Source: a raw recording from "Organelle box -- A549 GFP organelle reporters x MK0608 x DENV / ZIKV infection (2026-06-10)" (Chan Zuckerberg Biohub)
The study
Live human lung adenocarcinoma cells (A549), each well with one GFP organelle marker and one mCherry virus reporter, were imaged with or without dengue or Zika virus, and with the antiviral MK-0608 (blocks viral genome replication) or its solvent DMSO.

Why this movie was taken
It is one of 16 fields of the dengue, DMSO condition with this marker (well C2); other wells give uninfected and drug-treated comparisons. Fields of one well may overlap and are not independent replicates. Nobody chose it for what it shows. Top left: GFP-TOMM20 (mitochondrial outer membrane), a maximum projection that may not span the whole cell depth. Top right: label-free phase, one plane. Bottom left: mCherry pAL40, a dengue infection sensor; from general knowledge, such sensors are anchored in the endoplasmic reticulum and move into the nucleus if the viral protease cuts them. Bottom right: merge, GFP green, mCherry magenta. Spinning-disk confocal, 0.352 µm per pixel. Four frames, at 0, 6, 12 and 18 h after the first; filming began a few hours after virus was added, dose not given. Cells can move, divide or detach unseen between frames. Display contrast is fixed, gamma 0.7; bright parts can saturate. Bleaching, drift and focus are uncorrected.

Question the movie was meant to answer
Do the sensor's location and brightness, the mitochondria and the cells' appearance change over 18 h in dengue-exposed cells without antiviral, and if so, when and in which cells?

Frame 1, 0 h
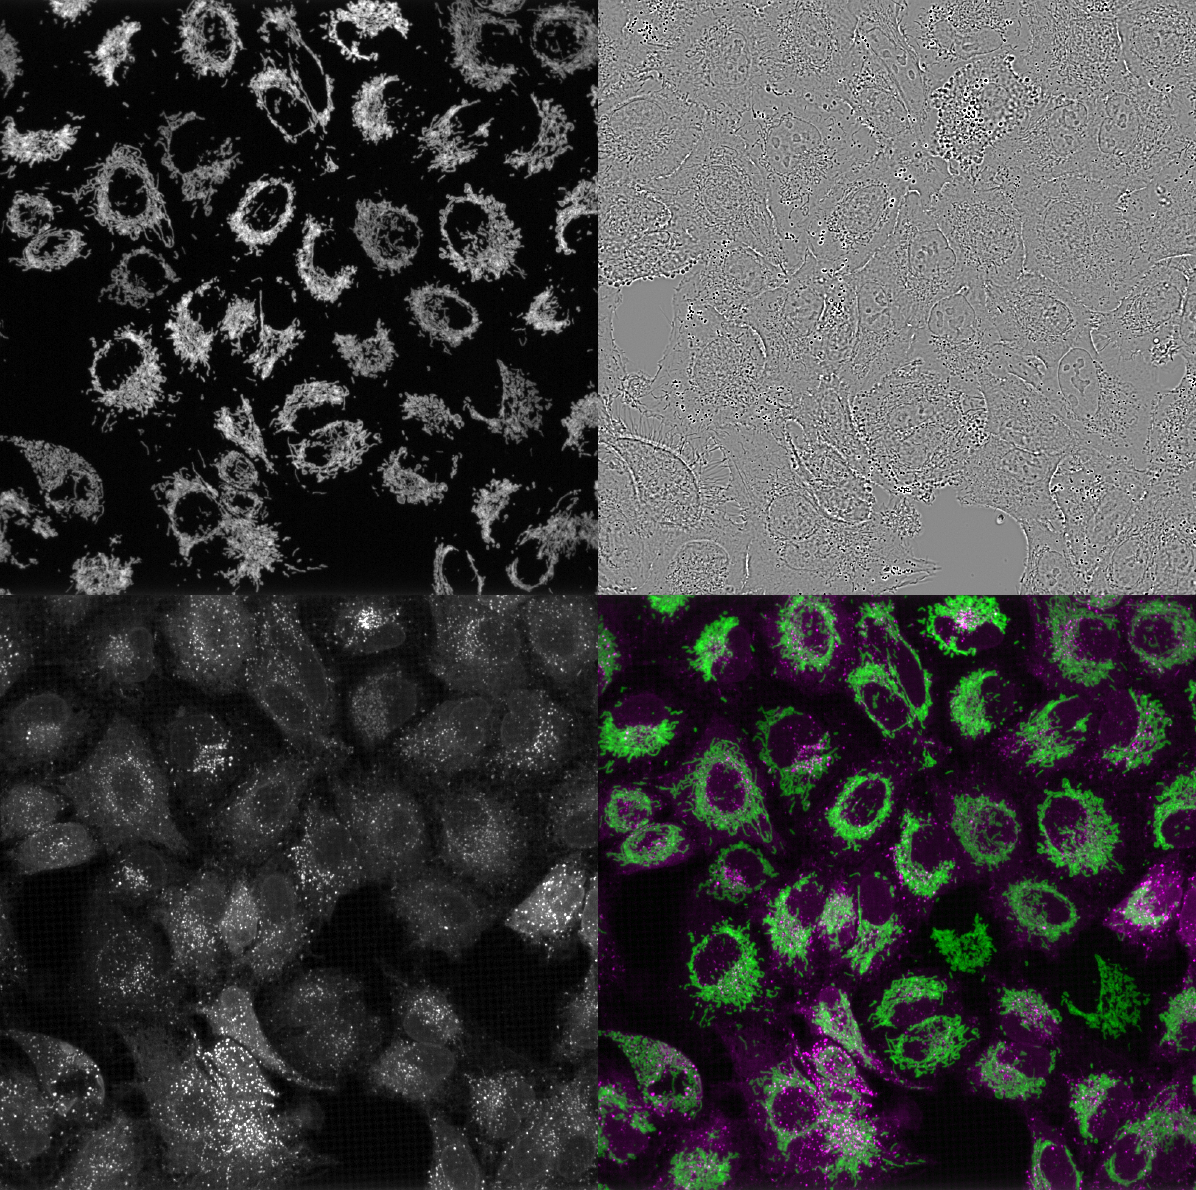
These A549 cells are alive, spread and nearly confluent, and at this early stage none clearly shows the sensor response expected of dengue infection. Dengue normally enters by endocytosis, and its RNA is translated at the endoplasmic reticulum (ER) into a polyprotein that the viral NS2B-3 protease helps cut. RNA replication then proceeds in remodelled ER membranes. If pAL40 works like other ER-anchored sensors (PMC9640912), that protease would free mCherry to enter the nucleus, so nuclear signal would report viral protein activity rather than virus entry. With only DMSO present, replication is not blocked.

Here pAL40 gives a dim haze with faint rims around several nuclei, as an ER and nuclear-envelope protein should, plus many puncta, often clustered beside the nucleus. No nucleus stands out strongly above its cytoplasm. The puncta are probably mCherry accumulating in lysosomes, where its fluorescence persists (PMC3931630), though this is untested. Sensor level varies widely: a few cells are bright, while at least two with clear mitochondria have almost none and could not report infection.

GFP-TOMM20 outlines mainly threadlike mitochondria gathered around or to one side of each nucleus, but some cells already carry short, curled or swollen profiles. In other work dengue has been reported to elongate mitochondria or, through its protease, to fragment them (PMC4696832), so this mixed pattern is the baseline. Phase shows flat cells with intact nuclei and nucleoli; one is packed with dense granules, perhaps lipid droplets or stress vacuoles, but infection cannot be inferred from that.

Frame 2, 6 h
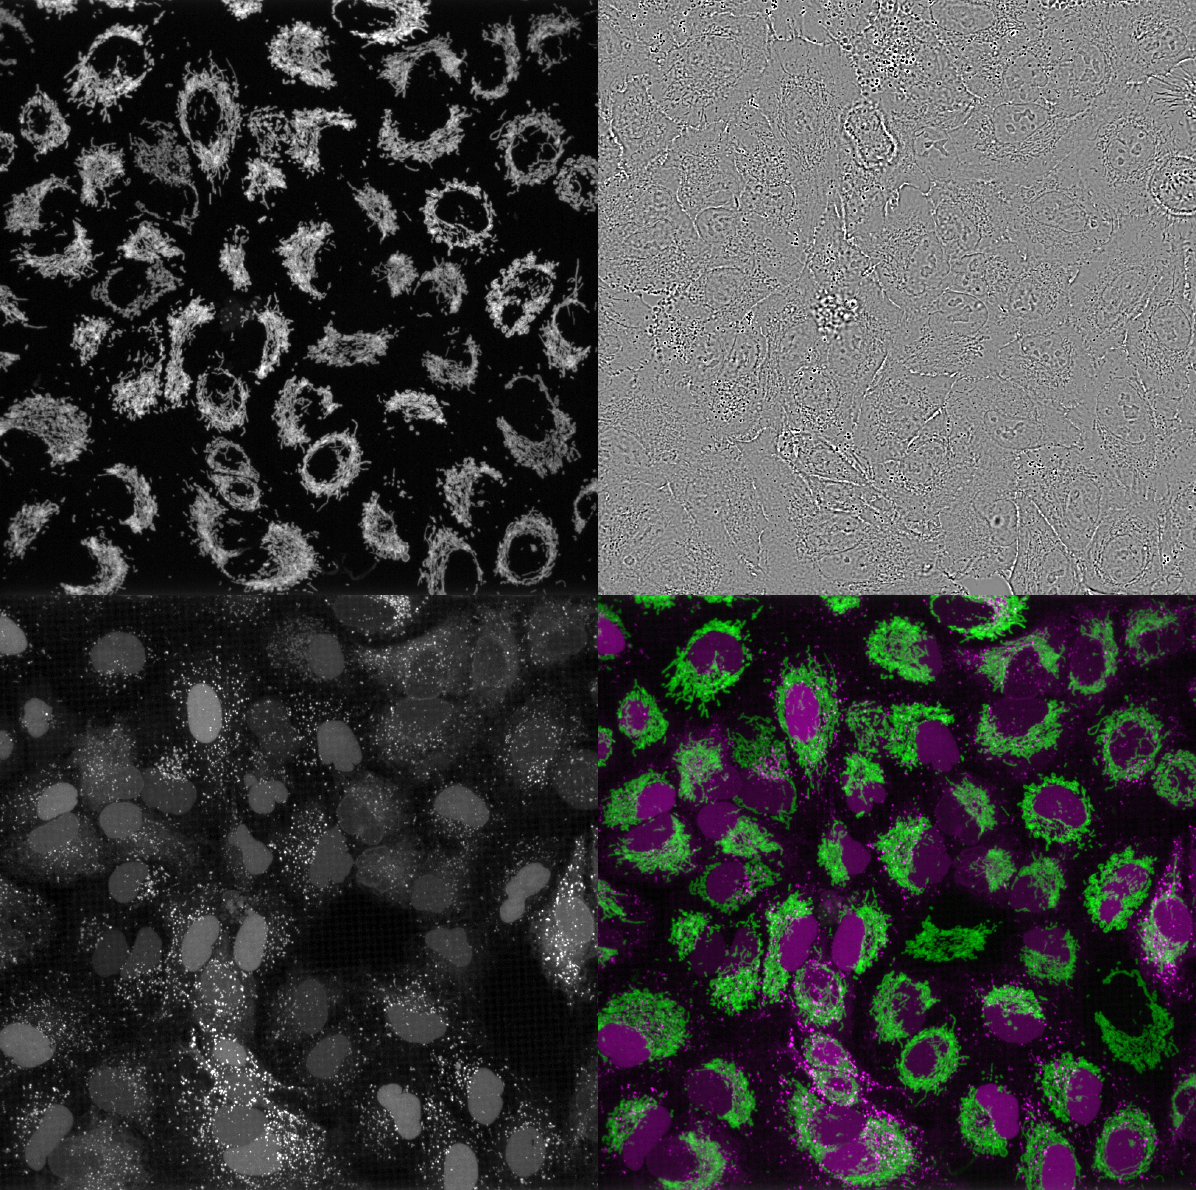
Over these 6 h, most sensor-bearing cells have moved pAL40's mCherry from cytoplasm to nucleus. About 29 nuclei now exceed twice the signal of their surroundings, where none did at 0 h; they stand out as smooth, filled ovals while the cytoplasmic haze fades. This is the response expected if dengue polyprotein has been translated and its protease is cutting the sensor off the ER. Uninfected fields show no such filled nuclei at this time, and neither does a dengue field given MK-0608, so virus-independent cleavage is unlikely and early switching probably needs viral RNA replication. So many cells switching within one interval suggests near-synchronous first infections rather than spread from a few cells.

Nuclear levels vary, probably reflecting sensor expression as well as protease timing. A group near one edge, and single cells scattered elsewhere, still have nuclei little brighter than cytoplasm, so those cells may be uninfected or lagging. Puncta persist, and sensor-poor cells remain uninformative.

Mitochondria stay mostly threadlike; curled or ring-shaped ones in a few cells resemble some at 0 h. Cells have nearly closed the earlier gaps. One rounded cell still tethered by retraction fibres is probably entering division. One blebbed cluster with almost no TOMM20 is probably a dying cell or its remains, but widespread death is absent.

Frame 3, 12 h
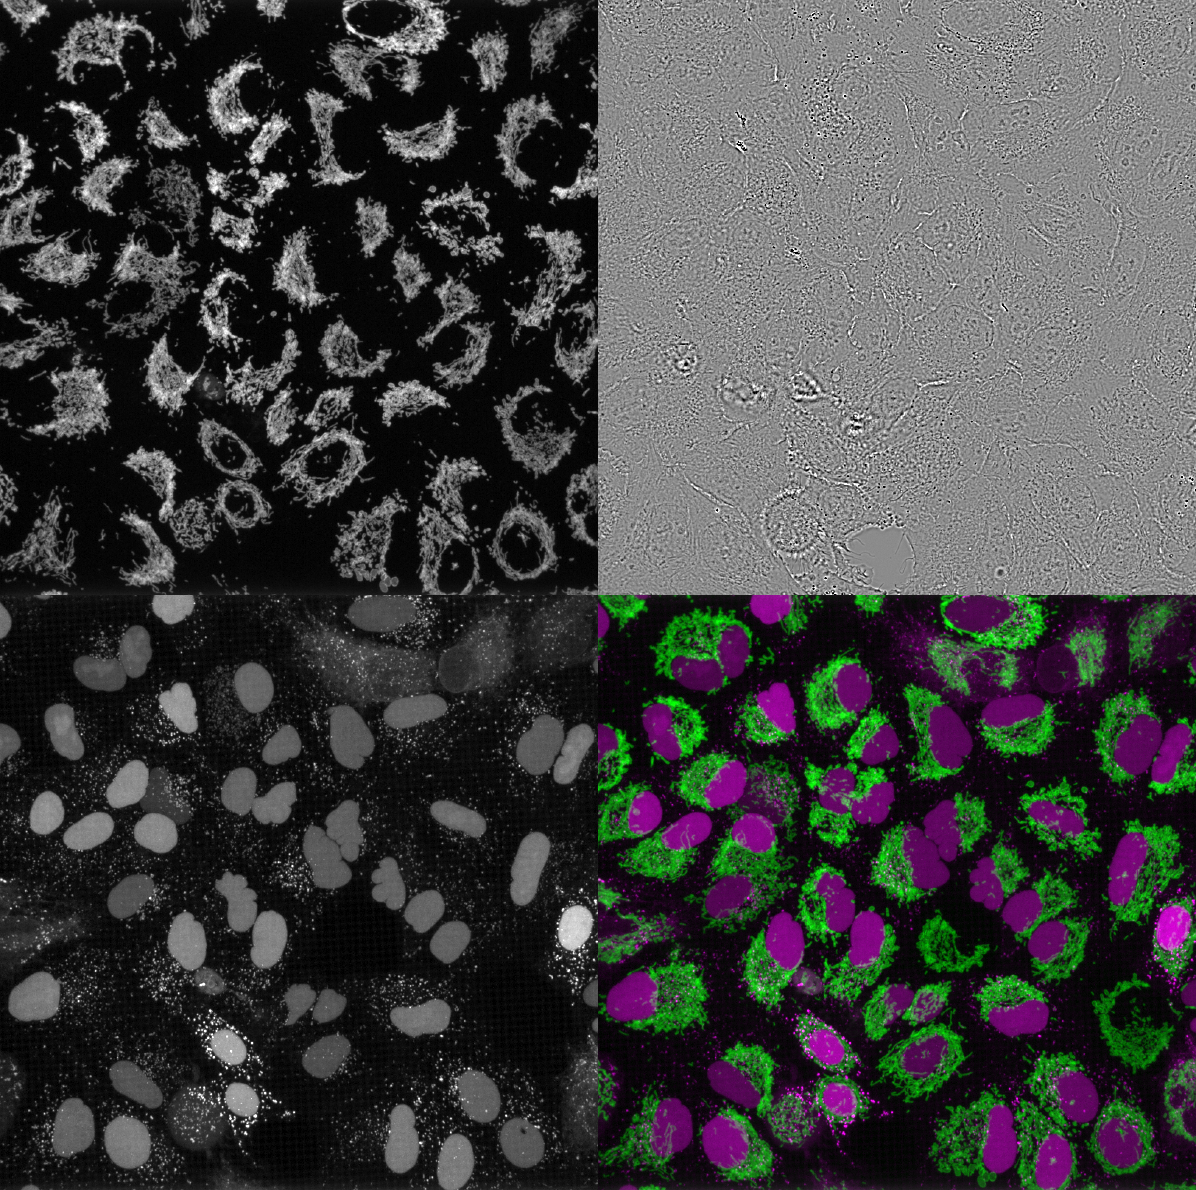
Dengue protease activity has probably now reached nearly all sensor-bearing cells. About 39 nuclei are filled, against about 29 at 6 h, their typical signal is roughly 1.6 times higher, and the cytoplasmic haze has largely gone. Part of the lagging group has switched. So has one of two neighbouring compact, puncta-rich cells: the other's nucleus was already filled at 6 h. Several cells near that edge and a few along other sides keep hazy cytoplasm and little nuclear excess, so they are late, uninfected or resistant. These late switches could be slower first infections or early spread; 6 h sampling cannot separate them.

In at least three nuclei the freed mCherry gathers in bright internal patches, probably nucleoli, whereas most nuclei fill evenly. A strongly basic nuclear-import tag binding nucleolar RNA could do this, but the sequence of pAL40 is not given.

Mitochondria differ between cells. Many keep threadlike networks, while several contain short, swollen or ring-shaped TOMM20 profiles, some in cells with nuclear sensor. Uninfected fields contain similar cells, so these shapes cannot be read as a dengue effect. Several nuclei are deeply lobed.

Phase shows more blebbed bodies, probably dying cells or debris. A gap has opened where a sensor-bright cell lay at 6 h, so that cell moved or detached. One rounded cell with diffuse mCherry, short dispersed mitochondria and retraction fibres is probably in mitosis, though it could be detaching. Most cells remain spread.

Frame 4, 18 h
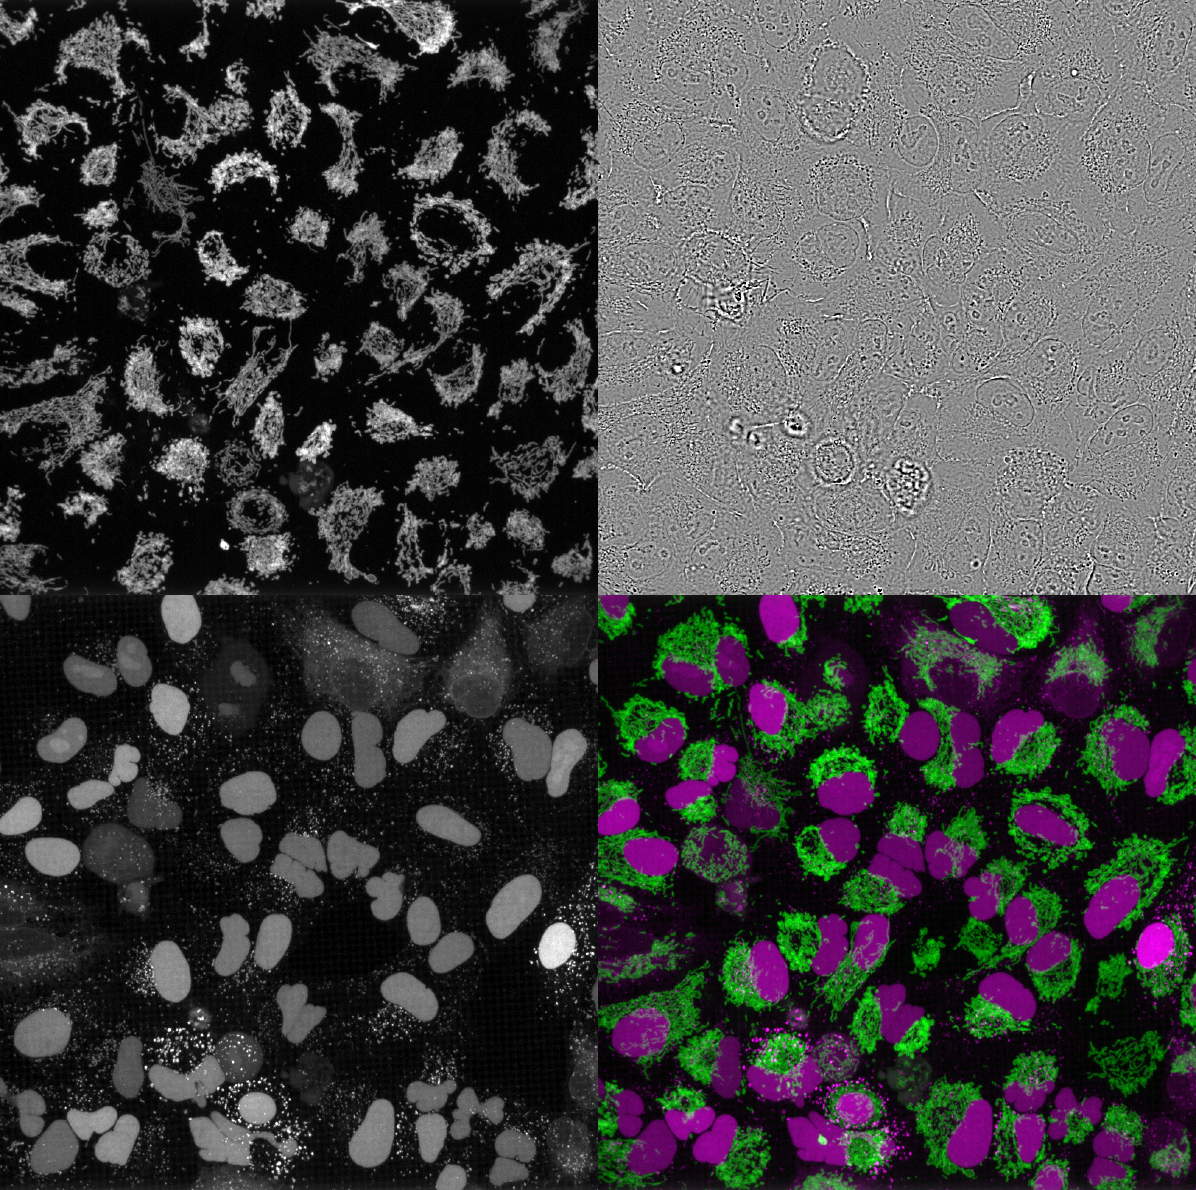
The sensor response has largely plateaued in cell number: about 41 nuclei are filled, against about 39 at 12 h, although their typical signal still rises by some 15 to 20%. This fits a protease that has already released most ER-anchored mCherry, with newly made sensor probably still being cut. A few cells still hold pAL40 in a cytoplasmic haze, some with a faint rim around a nucleus little brighter than its surroundings, suggesting largely uncleaved sensor. Three lie together along the same edge and the others singly or in pairs along other sides. They lie beside switched cells, so any spread has not visibly reached them; they may be uninfected, resistant or later still.

Mitochondria remain mixed. Some cells have compact networks of short or granular TOMM20 profiles, while well-spread cells, including some with nuclear sensor, keep long threads. Uninfected cells at this time show the same range, so no dengue-linked fragmentation is evident, and protease activity alone does not predict it.

The former gap has closed, and small, paired or lobed nuclei crowd nearby, suggesting unseen divisions or migration. One large rounded cell, pinched by a septum, has dim mCherry throughout and two small brighter nuclear bodies. It is probably finishing mitosis, with sensor re-entering its daughter nuclei, so a cell can still divide in this dengue-exposed layer. Other rounded cells with diffuse mCherry fit mitotic nuclear-envelope breakdown or loss of integrity. The internal nuclear patches persist. One blebbed body with faint, diffuse TOMM20 is probably a dying cell. Most cells remain attached, so widespread killing is not evident by 18 h.

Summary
Dengue RNA is translated at the ER into a polyprotein that the viral protease helps cut. If pAL40 works like other ER-anchored sensors (PMC9640912), this protease also frees its mCherry to enter the nucleus. At 0 h the sensor formed a cytoplasmic haze with puncta, and no cell clearly showed a response. By 6 h most sensor-bearing nuclei had filled (about 29), so the first switches fell between 0 and 6 h. By 12 h about 39 were filled, more strongly, and the haze had faded. By 18 h the number had plateaued at about 41, though a few cells along several sides of the field kept a cytoplasmic haze. Two uninfected fields, one with DMSO and one with MK-0608, showed no clear response at any time. One dengue field given MK-0608 had none at 6 h, then filled more dimly by 12 h and widely by 18 h, as if the drug delayed rather than abolished protease production there.

Mitochondria were mainly threadlike, with some short, swollen or ring-shaped profiles at every time. Uninfected fields showed the same mixture, so no dengue effect on their shape is evident. A few blebbed bodies, probably dying cells or debris, were present from 6 h, and at least one cell was probably dividing at 18 h. Most cells stayed attached. The sequence fits fairly synchronous viral protein production without widespread killing.

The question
The movie answers most of this for the sensor. Most sensor-bearing cells switch between 0 and 6 h, more by 12 h, and a few remain unswitched at 18 h. Nuclear brightness rises mainly between 0 and 12 h, then slightly. The comparison fields make dengue the likely cause, with one or two fields per condition. Mitochondrial shape varies between cells but does not clearly change with time or track nuclear sensor. Phase shows crowding and a few rounded or blebbed cells; such cells also occur without virus, and there is no general cytopathic effect. Sensor-poor cells cannot report infection, and 6 h sampling cannot give exact onset times or follow every cell.

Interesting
1. Three unswitched cells lie together at one edge from 6 to 18 h, and others sit singly or in pairs along other sides, all beside switched cells. They could share ancestry, an antiviral state or low protease activity. The clustering is suggestive only: the field's edge is arbitrary and this is one field. Staining for dengue NS3 or double-stranded RNA and an interferon-response protein, plus frequent-interval lineage tracking, would separate these.

2. Deeply lobed, paired or apparently multipart nuclei are conspicuous at 12 and 18 h. They also appear in other dengue fields, including one with MK-0608, while nuclei in an uninfected field look mostly oval in phase. They could reflect faulty division, crowding or nuclear deformation. I am fairly sure of the shapes but unsure they are caused by virus or increase, because filled nuclei reveal lobes better. A DNA dye, lamin staining and imaging every few minutes, with uninfected controls, would test this.

3. Sensor puncta persist after the haze fades, but in many cells become sparse and scattered, while a few cells keep very bright ones. Uninfected cells keep both haze and puncta. Cleavage may reduce delivery of sensor to lysosomes while older mCherry survives there. This is tentative, since bleaching or focus could contribute. LAMP1 colocalisation, lysosome inhibition and a cleavage-resistant sensor would test it.

